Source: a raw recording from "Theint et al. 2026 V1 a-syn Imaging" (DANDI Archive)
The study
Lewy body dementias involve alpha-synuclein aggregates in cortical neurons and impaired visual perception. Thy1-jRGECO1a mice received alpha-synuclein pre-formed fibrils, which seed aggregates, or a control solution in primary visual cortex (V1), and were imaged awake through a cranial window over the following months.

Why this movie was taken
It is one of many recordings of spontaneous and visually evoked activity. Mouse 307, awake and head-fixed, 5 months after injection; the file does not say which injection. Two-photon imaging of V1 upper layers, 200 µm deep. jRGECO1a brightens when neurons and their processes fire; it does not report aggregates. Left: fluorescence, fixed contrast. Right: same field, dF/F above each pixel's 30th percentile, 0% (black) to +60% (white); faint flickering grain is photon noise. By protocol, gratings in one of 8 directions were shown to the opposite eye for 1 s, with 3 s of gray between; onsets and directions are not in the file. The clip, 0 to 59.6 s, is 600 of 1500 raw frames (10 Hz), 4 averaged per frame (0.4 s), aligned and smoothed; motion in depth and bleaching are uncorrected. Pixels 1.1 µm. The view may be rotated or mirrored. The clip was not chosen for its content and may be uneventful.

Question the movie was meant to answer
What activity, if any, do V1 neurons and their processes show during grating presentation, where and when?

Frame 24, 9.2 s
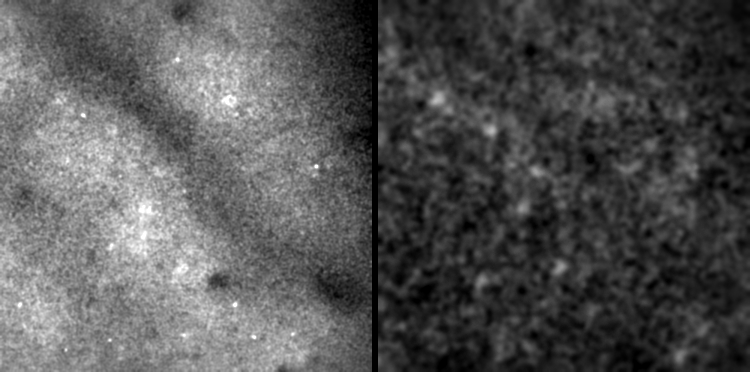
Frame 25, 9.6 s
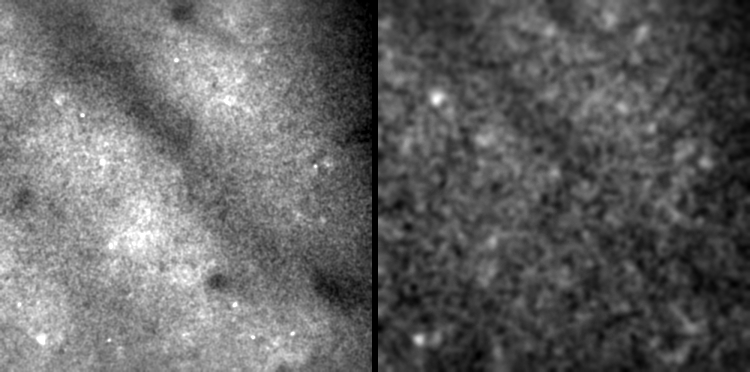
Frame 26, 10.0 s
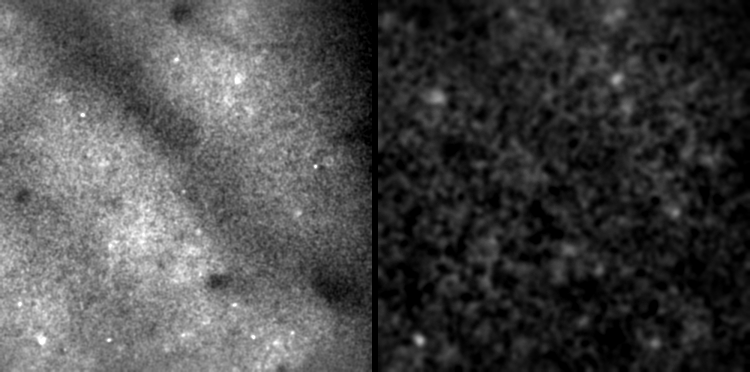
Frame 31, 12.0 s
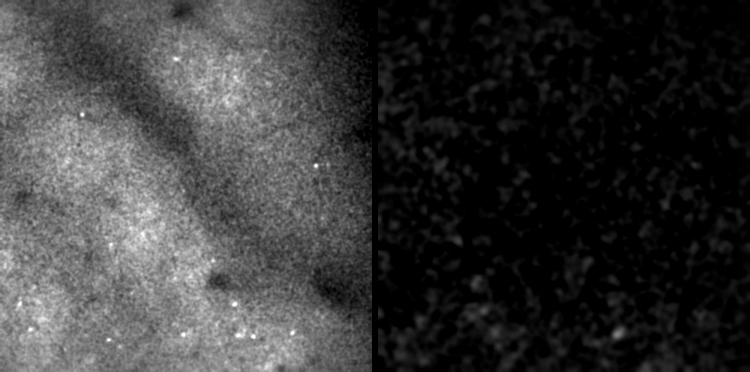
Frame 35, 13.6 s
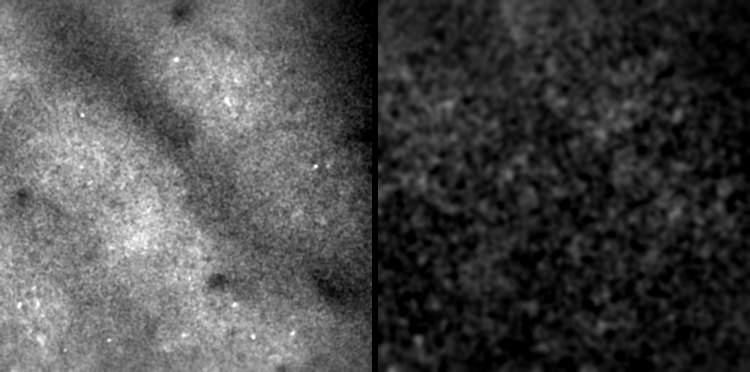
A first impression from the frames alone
The same soma-sized source appears to join two strong neuropil waves 27 s apart and outlast each crest. Seen: a round source is weak at 9.2 s, peaks at 9.6 s and is about half as bright at 10.0 s. A source at what looks like the same position is bright at 36.8 s and dimmer at 37.2 s. Both times it accompanies a strong shared rise and keeps more contrast than the neuropil as the wave falls. The notes treat the two events separately. Inference: one neuron may be recruited when shared input is strong, or when its preferred direction returns. A depth state shared by both waves could also bring the body into the plane.

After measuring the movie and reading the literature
One visual neuron joins two shared waves
One nerve cell beside a blood vessel really does light up in two large shared brightenings about 27 seconds apart, but it is weak or not detectable in four others of similar size and fades much as other cells do, so this looks like ordinary selective firing; whether the visual stimulus caused it cannot be told.

What could not be tested comes first: grating times and directions, treatment and true depth motion are not available, so the cause of this cell's firing is open.

Seen: the first reader suspected that a round source at a vessel's edge in two strong waves, at 9.6 s and 36.8 s, was the same one. It is, in 2 of 2 events. Peak centroids differ by under a pixel and the source stands 32% and 36% above its surround. Among 400 positions on similar brightness edges none reaches half that strength at both times (best 3.2 against 6.4 noise units), so vessel-edge motion is unlikely. Bright points, sharpness and lateral shift do not predict it, although points were slightly dim in event 1.

Could processing make it? The measurement used the fluorescence panel with a local annulus, so the dF/F baseline and display scale cannot. Averaging four frames blurs timing but cannot place a round spot twice in one position. The 60 s excerpt limits the count to two events.

Does it follow wave strength? Partly, and the evidence is mixed. It is clear in 2 of the 6 strongest trial-length bins, weak in two and undetected in two. Peak excess correlates with peak field over 15 bins (0.61) but not once the two events are removed or when the local annulus is used. A second source fires in the same two waves, and 3 of 7 recurrent sources here fire only in top waves, more than chance (p 0.013). That favours some shared drive. In the same field without gratings it probably fires weakly once and misses the largest wave.

Are the waves visual? The field has a 4 s component in 3 of 4 grating movies and neither spontaneous one, but stray light is not excluded in one of the three. Here it explains only about 14% of field variance, and both event waves are mostly outside it. I therefore withdraw 'largely grating-evoked'. They may be unusually large single-trial responses or changes of state.

The 'outlasting' is not special: the cell keeps 77-79% of its peak after 0.4 s; three of four other somata keep 79-89%, one 18%; the annulus keeps 40-49%.

The nearest opened work, PMC5519560, already shows coherent V1 neuropil responses joined unreliably by somata. Nothing new in principle remains. The source paper could not be opened. The observation is correct; the proposed causes remain undecided for this one cell.

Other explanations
1. Neuron recruited when shared input is strong, about 25% (raised). For: both events at high field (circular shift p 0.007, the floor of the test); across 15 bins peak excess follows peak field (Pearson 0.61, p 0.015; Spearman 0.49, p 0.064); weak excess also at two further strong waves; 3 of 7 recurrent sources in this movie fire only in top waves (p 0.013), and a second source, (278,343), fires at frames 26 and 93, that is in the same two waves, and also at frame 16 in a third at lower threshold. Against: without the two event bins Spearman is 0.24 (p 0.43); with the local annulus it is 0.16 (p 0.56); no clear signal at crests 65 and 109; none in the strongest spontaneous wave; source chosen because it was seen in waves.
2. Preferred direction returns, about 20%. Evidence under best explanation; onset gap 27.6 +/- 0.4 s is near seven 4 s trials, so not the same step of a strictly cycled 8-direction order (inference; randomised order not excluded).
3. Depth motion brings the soma into plane, about 6%. For: points 5-7% dimmer in event 1 and sharpness lower at both peaks. Against: event 2 points not dimmer; frame 14 equally dim (0.91) with no source; correlation 0.01. A z-stack test cannot be run.
4. Vessel-edge, averaging or display artefact, about 3%. See full report.
5. Two adjacent cells, under 5%; the separate neighbour at (43,96) fires at 25.6 s.
6. Alpha-synuclein effect: not testable.

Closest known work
Nearest: PMC5519560 (opened, passages). Neuropil in mouse V1 layer 2/3 responds to gratings coherently over at least 200 um and more reliably than adjacent somata. Same: a soma joining only some field-wide waves. Differs: OGB/GCaMP6s, many cells, known stimuli. Left as new: nothing of principle, only one more example cell.
PMC6181368 (opened, passages): Thy1-jRGECO1a V1 cells tuned to gratings in 8 directions; half-decay 110-180 ms, anaesthetised. The source's 77-79% retention after 0.4 s is slower than that, as in three of four other somata here; continued firing and 0.4 s bins may explain it (inference).
PMC7224697 (opened, passages): V1 neurons vary broadly in population coupling; about 15,000 cells.
PMC8643497 (opened, passages): fibril-seeded mice, S1, higher whisking-related correlation, transient kinetics unaltered.
PMC8376248 (not opened, abstract): recurring V1 ensembles.

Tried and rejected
Additive monitor light: rejected in this movie (4 s amplitude 1.6-2.0% of brightness in every octile) and in rec_16236324, but NOT in rec_16236272, where amplitude is nearly brightness-independent (slope 0.0055, intercept 4.33); that movie's rhythm may include stray light. rec_16236157, a grating movie, has no 4 s rhythm (p 0.70), and in rec_16235873, a spontaneous one, 0.25 Hz power was 8.8 times median (rank 8) though the fold test is null (p 0.73). Soma onsets are not locked to the 4 s cycle (107 onsets, Rayleigh p 0.999). Soma onsets favour raised field in 6 of 6 movies, partly expected if somata add to the field mean. Earlier statement that wave-joining sources are at chance here: wrong for this movie (3 of 7, p 0.013). Common direction by pattern: no support. Not possible: 1500 raw frames, stimulus log, z-stack, treatment.

